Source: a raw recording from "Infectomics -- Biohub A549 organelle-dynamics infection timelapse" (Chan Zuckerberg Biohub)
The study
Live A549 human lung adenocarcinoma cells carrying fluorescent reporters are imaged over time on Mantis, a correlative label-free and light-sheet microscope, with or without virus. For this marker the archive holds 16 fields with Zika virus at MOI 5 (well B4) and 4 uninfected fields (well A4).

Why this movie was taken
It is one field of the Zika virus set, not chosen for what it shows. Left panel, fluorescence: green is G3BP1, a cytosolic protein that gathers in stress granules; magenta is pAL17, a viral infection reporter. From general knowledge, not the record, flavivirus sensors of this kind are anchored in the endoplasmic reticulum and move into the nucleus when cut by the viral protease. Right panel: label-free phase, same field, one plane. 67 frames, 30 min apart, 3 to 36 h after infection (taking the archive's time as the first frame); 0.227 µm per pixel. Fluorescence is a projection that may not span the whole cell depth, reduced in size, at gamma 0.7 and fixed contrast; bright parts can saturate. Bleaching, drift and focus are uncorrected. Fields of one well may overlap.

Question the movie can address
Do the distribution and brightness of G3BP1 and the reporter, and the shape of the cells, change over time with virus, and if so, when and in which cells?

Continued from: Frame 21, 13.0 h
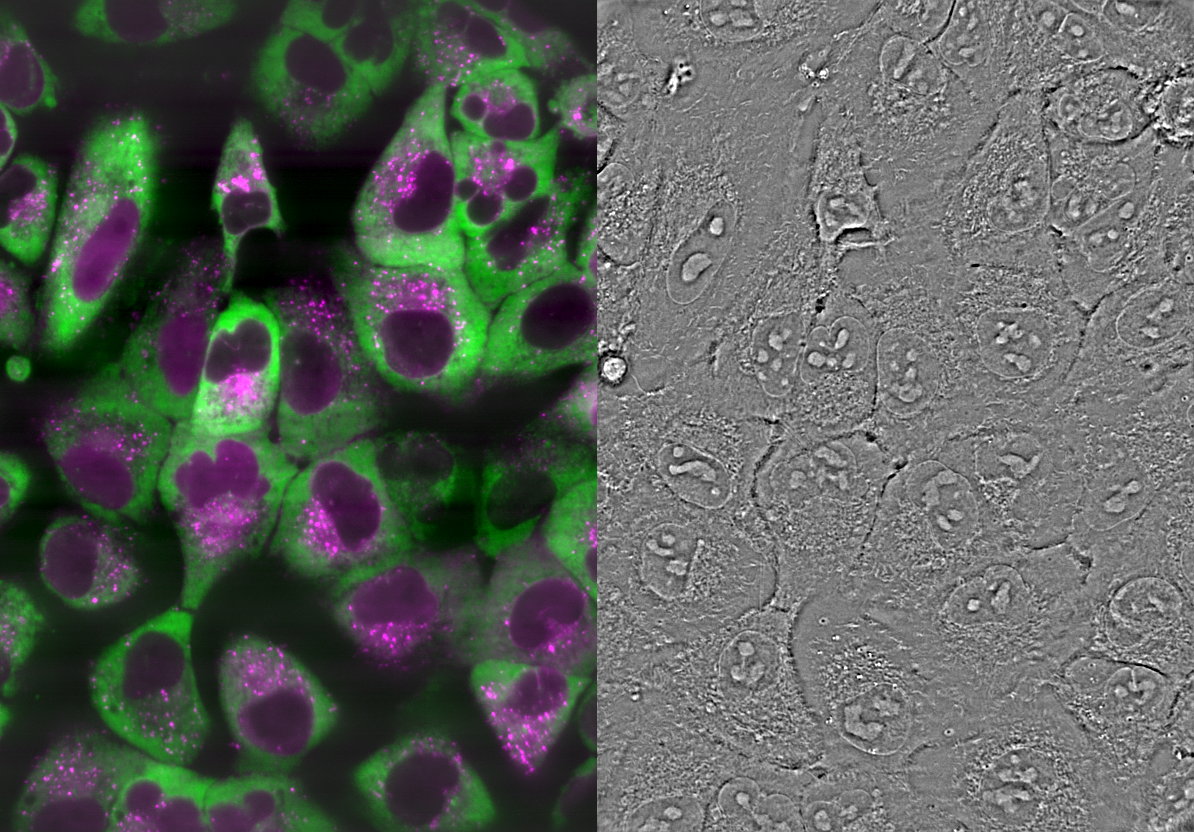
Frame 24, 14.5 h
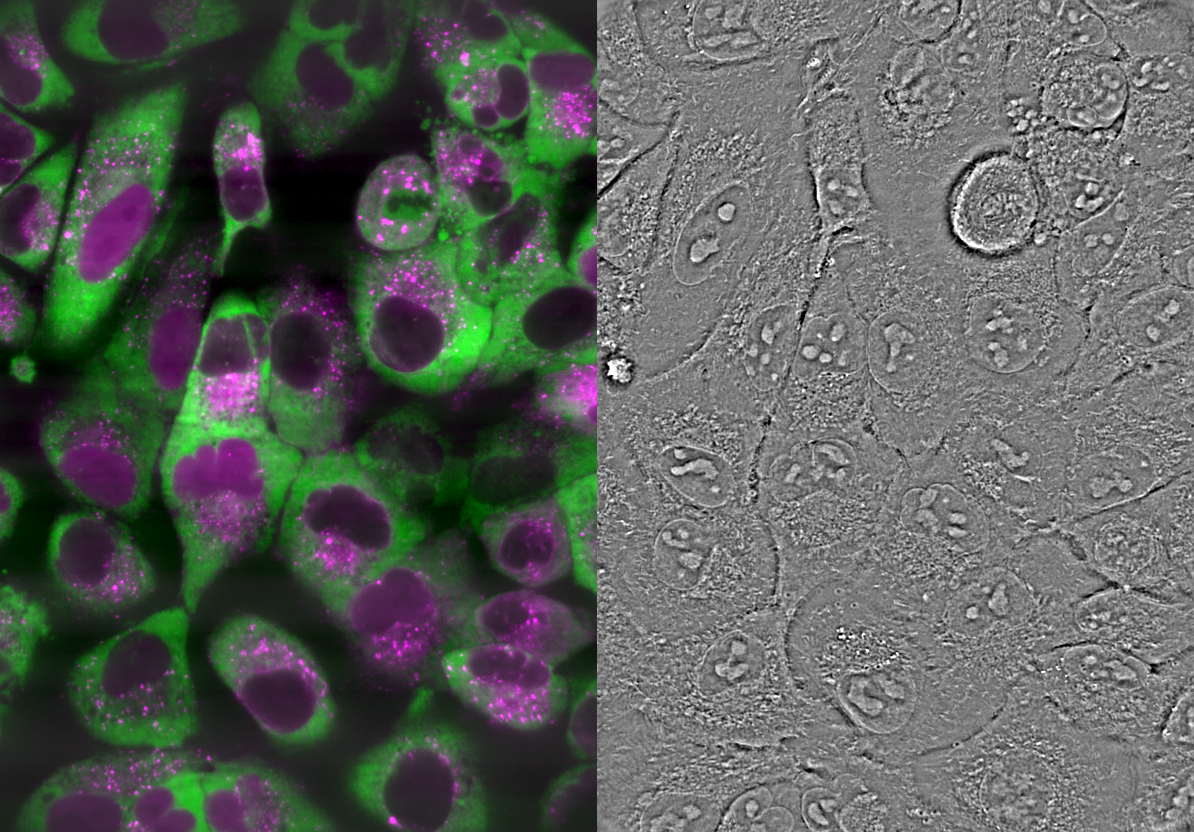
The elongated cell bordering the upper gap now has stronger evidence of viral protease activity. Its nuclear pAL17 brightens further, to about three times its 10.5 h level by 14.5 h, without further nuclear narrowing, weakening the shape explanation at 13.0 h. It is no longer alone: the central cell with the lobed nucleus climbs from a flat level before 12.5 h to about one and a half times that by 14.0 h, and a flat cell beside it nearly doubles more gradually from 10.5 h. NS2B-NS3 is probably reaching an effective level in these cells first, although uneven reporter expression could add to the contrast. Most other nuclei remain dim, and G3BP1 stays diffuse, so reporter entry comes without visible stress granules.

Division continues nearby. One cell, its envelope intact at 13.0 h, admits G3BP1 into its nuclear area by 13.5 h, shows two separated G3BP1-poor bands resembling anaphase at 14.0 h, and is two daughters by 14.5 h. A second rounds up by 14.0 h and then shows a bar-shaped G3BP1-poor zone, probably a metaphase plate. The mitotic cell at the field edge has re-spread by 13.5 h with a re-formed nucleus, its sister probably lying outside the field. Small G3BP1-containing droplets beside the multi-lobed daughter may be shed blebs or retraction remnants.

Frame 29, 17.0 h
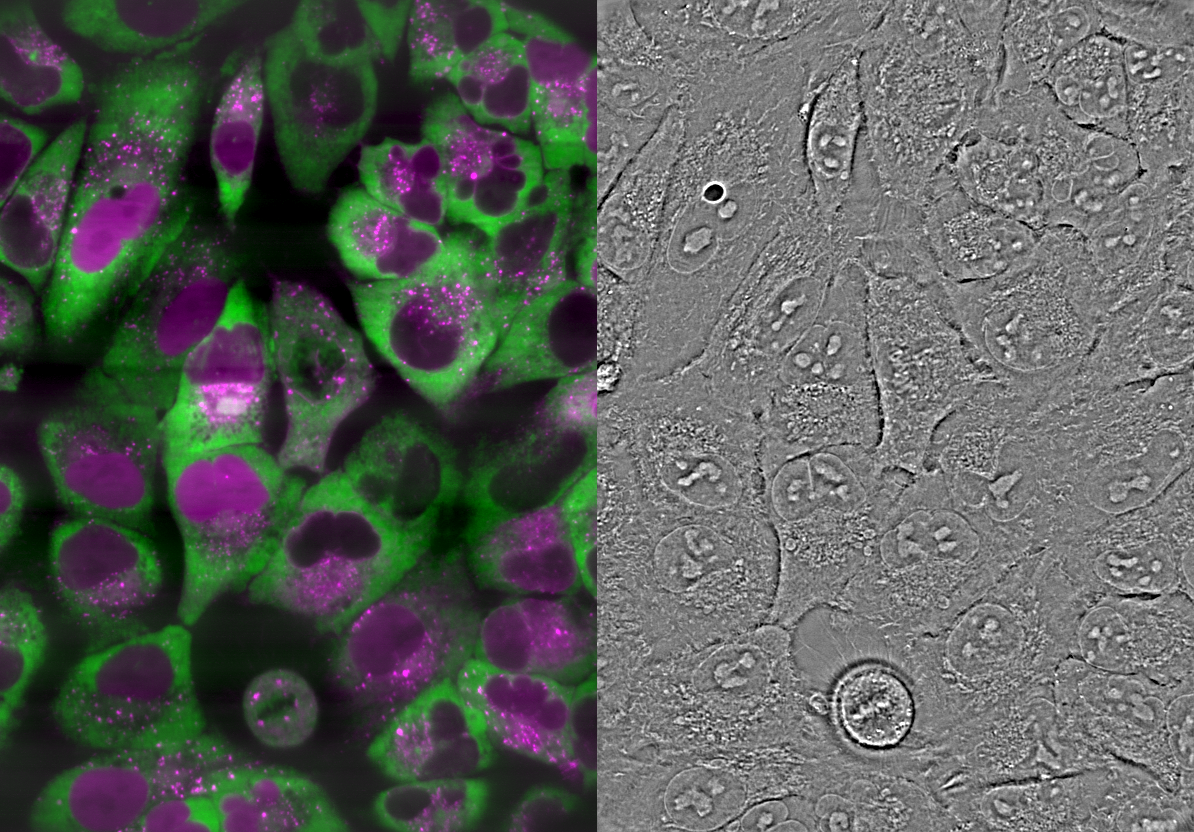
Viral protease activity is probably established in several cells now. In the central cell with the lobed nucleus, nuclear pAL17, already rising from about 13.5 h, reaches roughly twice its starting level and stays high as the lobes merge into a smoother outline, while the elongated cell's nucleus also remains bright. In the cell between them, which is the lower daughter of the first division, the nucleus begins to brighten from about 16.0 h. The compact pAL17 cluster indenting that nucleus has been there since division and does not brighten; what is new is G3BP1 gathering within it from about 16.0 h. Other work finds flavivirus replication compartments concentrated in perinuclear ER (PMC10754076) and G3BP1 in Zika replication complexes (PMC6613768), so this could be a replication site, but crowded organelles or cell thickness could also explain it. The re-spread edge daughter also gains nuclear pAL17, modestly, from about 14.5 h. G3BP1 forms no scattered stress-granule-like foci in these cells.

Beside the elongated cell's nucleus, a round G3BP1-free body, dark in phase, appears by about 15.5 to 16.0 h and enlarges, probably a fluid-filled vacuole; a link to infection is unproven.

Division continues elsewhere: the metaphase cell splits by 15.0 h with blebbing daughters, and another cell rounds and divides by 16.0 h. By 17.0 h, two more have entered mitosis, one with a plate-like chromosome zone.

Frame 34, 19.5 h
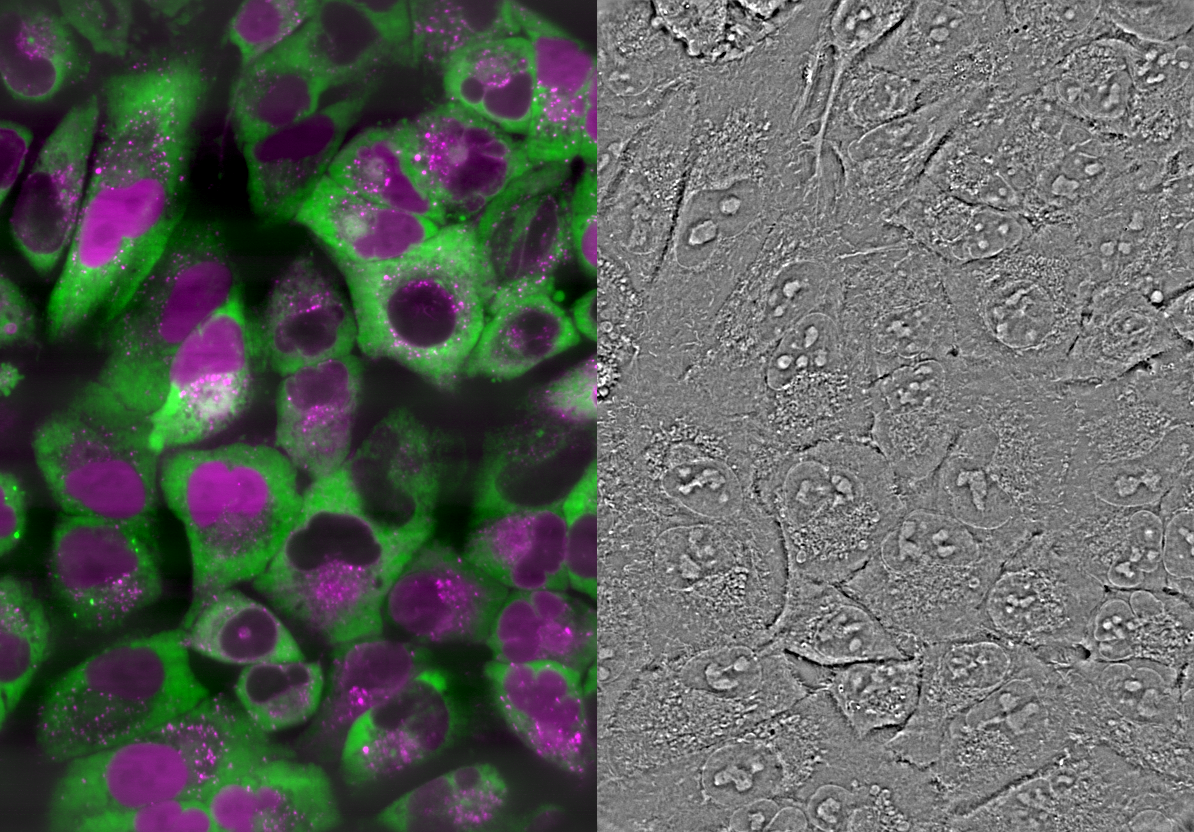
Viral protease activity is probably appearing in one cell after another, though many cells still lack it. The cell with the compact perinuclear mass keeps gaining nuclear pAL17, from about 24 to 44 arbitrary units between 17.0 and 19.5 h, and the mass persists while its nucleus smooths. That pairing is compatible with a replication-associated ER region, but does not prove it. In the crowded cluster, the two daughters of the earlier metaphase cell develop weaker pAL17- and G3BP1-rich masses from about 17.5 to 18.5 h, and their lobed nuclei brighten by 19.0 to 19.5 h. Nuclei in the large round-nucleus cell and the bilobed cell remain dim, so infection timing or reporter level differs.

G3BP1 condenses for the first time: bright cytoplasmic foci, separate from pAL17 puncta, appear in a cell at the field edge by about 18.5 h, and around the nucleus of a neighbouring side cell within the half hour to 19.0 h, then become fewer by 19.5 h. Rapid appearance and partial dispersal fit stress granules, probably from stalled translation, although other condensates are possible and the side cell's nucleus is only weakly pAL17-bright. The elongated cell loses its vacuole between 18.0 and 19.0 h, perhaps by emptying, without collapsing.

Mitosis continues: the two cells in mitosis at 17.0 h have both split by 18.0 h, and others follow. One stays unusually flat, shows a chromosome bar at 18.0 to 18.5 h, and divides by 19.0 h.

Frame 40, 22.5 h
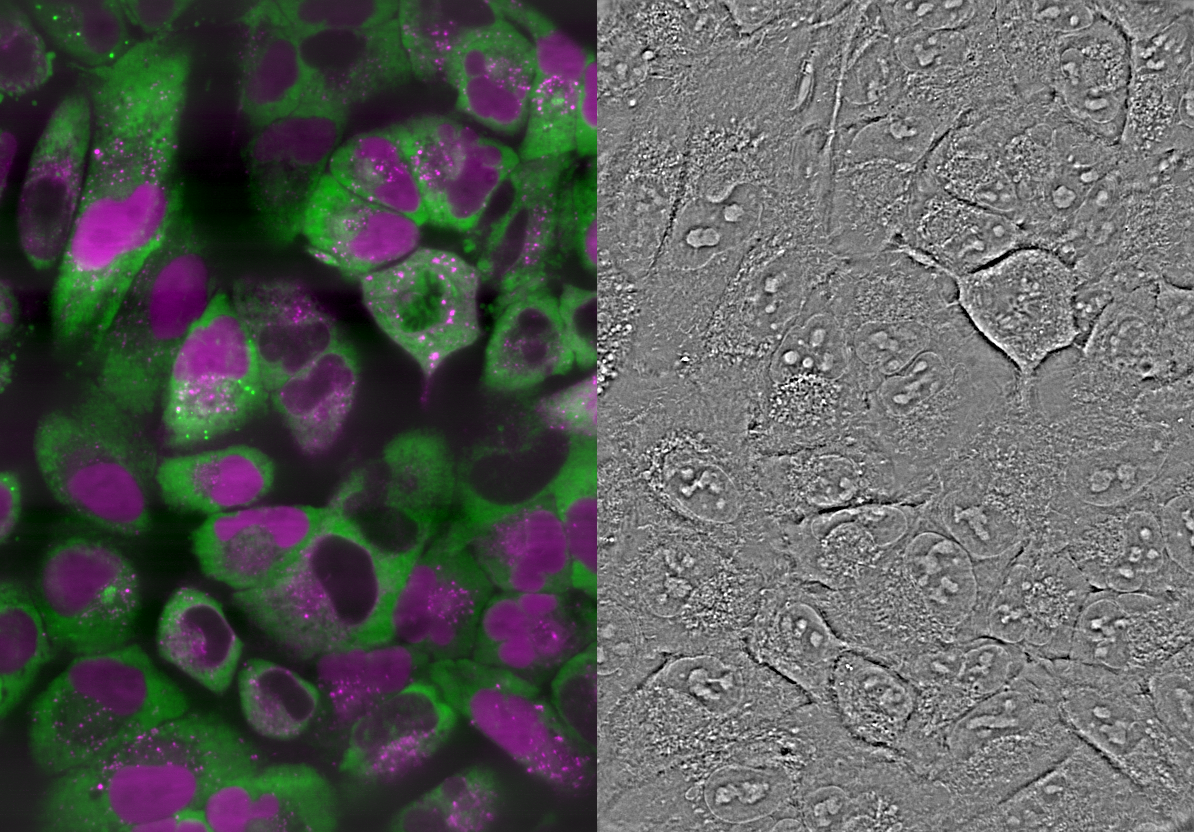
The protease-positive central cell divides, showing that reporter cleavage does not block mitosis. Its nucleus is intact at 20.0 h; by 20.5 h the envelope has broken down and the concentrated nuclear pAL17 spreads through the cell. A chromosome plate appears at 21.0 h and two daughters at 21.5 h. Both refill their nuclei with pAL17 by 22.0 h, supporting a soluble, imported reporter pool over nuclear shape as the source of the signal, while the adjacent bilobed nucleus, now smoother, stays dim.

In the cell with the perinuclear mass, small bright G3BP1 foci appear from about 21.5 h and multiply around the mass as it becomes less compact. They outlast the briefer scatter seen in the side cell at 19.0 h and could be stress granules, perhaps reflecting translational stress, though other condensates or vesicle-associated aggregates are possible. In the side cell G3BP1 has instead gathered into a perinuclear patch as its nuclear pAL17 slowly rises. A pAL17-positive cell at the upper edge also shows a few foci from about 21.0 h, but most positive nuclei lack them.

The round-nucleus cell contracts and loses its envelope by 22.5 h, leaving a G3BP1-poor rosette that fits prometaphase. A small cell rounds near 21.5 h but re-spreads undivided.

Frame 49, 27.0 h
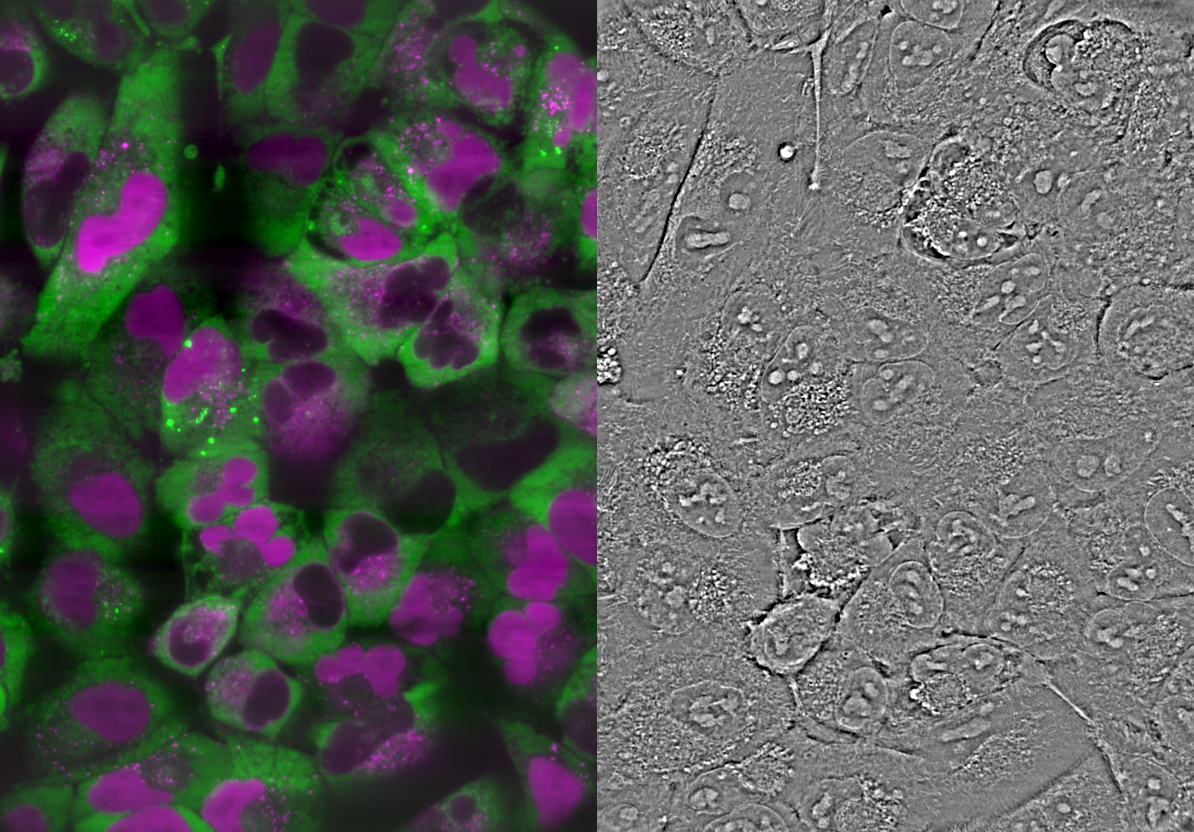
Infection is now probably damaging some protease-positive cells, while cells with dim nuclear pAL17 keep dividing. The two daughters of the central cell keep bright nuclei, but from 24.0 h these become deeply lobed around perinuclear masses. By 27.0 h the lower daughter has retracted, leaving lacy G3BP1-containing threads and coarse phase texture. In the upper cluster, G3BP1-poor spaces open at cell margins from about 23.5 to 24.0 h and ring two adjacent pAL17-positive cells, which look vacuolated and partly detached by 27.0 h. ER-derived vacuolation and paraptosis-like death follow Zika infection in other work (PMC6971992); here crowding or mitotic damage could contribute, and death is not yet certain.

In the perinuclear-mass cell, G3BP1 foci coarsen, some becoming elongated, and persist to 27.0 h, while its diffuse pool fluctuates. Long-lived condensates or aggregates are therefore as plausible as dynamic stress granules. The pAL17-positive cell at the upper edge gains more foci from about 24.5 h.

The round-nucleus cell divides by 23.5 h, and the large oval-nucleus cell goes from a rosette at 25.0 h to two daughters by about 26.0 h. All four daughters rebuild pAL17-dim nuclei, so mitotic mixing alone does not cause lasting nuclear reporter.

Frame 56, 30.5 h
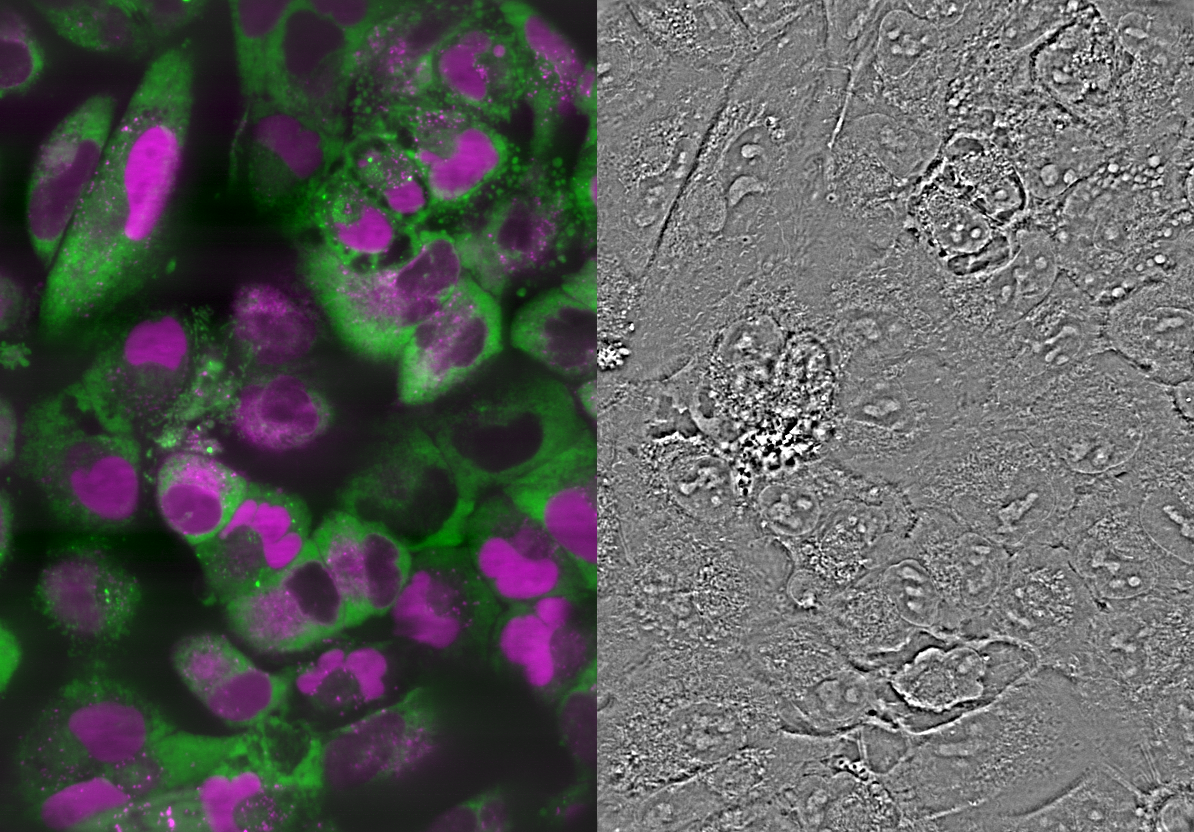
Two protease-positive cells break down, strengthening the link between infection and death. The central cell's upper daughter, intact at 28.0 h, is by 28.5 h a group of rounded pAL17-containing bodies and by 29.0 h G3BP1-rich lumps and pAL17 specks, an abrupt fragmentation resembling apoptosis. The perinuclear-mass cell follows: its nuclear pAL17 fades and narrows at 29.0 to 29.5 h, is lost by 30.0 h as the cell contracts into a speckled body, and by 30.5 h little G3BP1 remains within coarse phase debris. Failing nuclear and plasma membranes would release both soluble pools. Its foci preceded death by several hours, but need not have caused it.

The lower daughter, which looked closer to dying at 27.0 h, instead re-spreads with bright nuclear lobes, so that retraction was reversible; it shows its first few G3BP1 foci by 30.5 h. The vacuolated upper-cluster pair also persists. New vacuolation begins near the lower edge: one cell with bright nuclear lobes becomes a compact body inside a wide clear compartment in phase by 30.0 h, and another's cytosol turns lacy with G3BP1-poor holes.

A small cell migrates toward the debris, rounds, and gains nuclear pAL17 from about 29.0 h, probably new protease activity, though rounding could contribute. Over two dim neighbours of the dead cell, reporter haze covers blurred nuclei; this is probably overlying cytoplasm, not nuclear entry. A cell to the side keeps small G3BP1 foci without collapsing.

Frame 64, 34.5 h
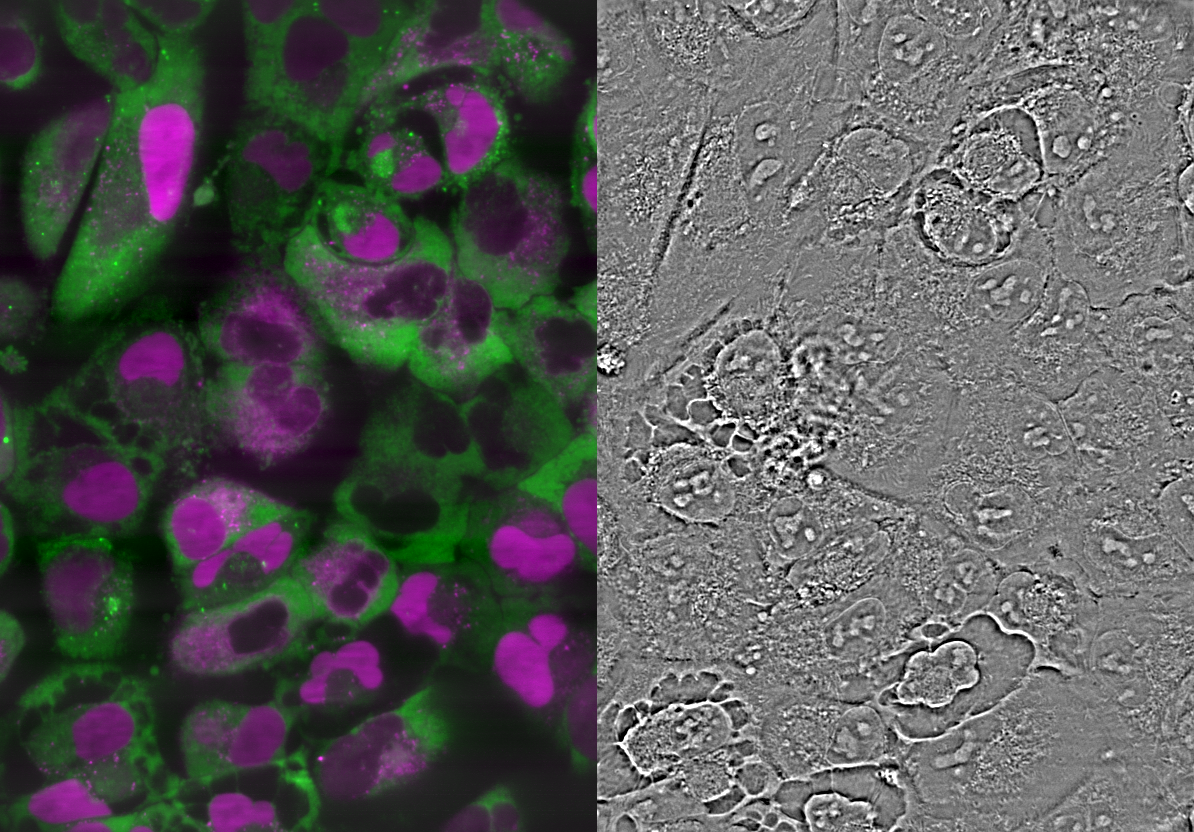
Vacuolation is becoming the main damage in cells with protease activity. From about 32.0 h, another pAL17-positive cell near the lower edge is ringed by G3BP1-poor compartments that enlarge by 34.5 h, leaving cytosol as a lacy network scalloped in phase, and the cells already affected there swell further. Similar voids expand beside the debris. Zika makes ER-derived vacuoles swell in other work (PMC6971992), probably explaining this, but no ER marker confirms their origin. In the upper cluster, G3BP1-poor crescents open beside two compact, bright-nucleus cells and close again within 30 to 60 min, which suggests fluid compartments that fill and empty or shift; giant vacuoles or cell-in-cell enclosure could fit. Within these compact cells G3BP1 gathers into a bright perinuclear body from about 32.5 h. All these nuclei still retain pAL17, so swelling has not yet breached them.

The dead cell's G3BP1 remnants fade. Its two neighbours show nuclei dimmer than their surrounding reporter, while the small rounded cell's nucleus keeps brightening. In the lower daughter beside it, small G3BP1 foci multiply by 31.5 to 32.5 h, and in the side cell foci cluster beside the nucleus without collapse. A pAL17-dim cell is rounded with a chromosome plate at 31.5 h and appears as two daughters by 32.0 h.

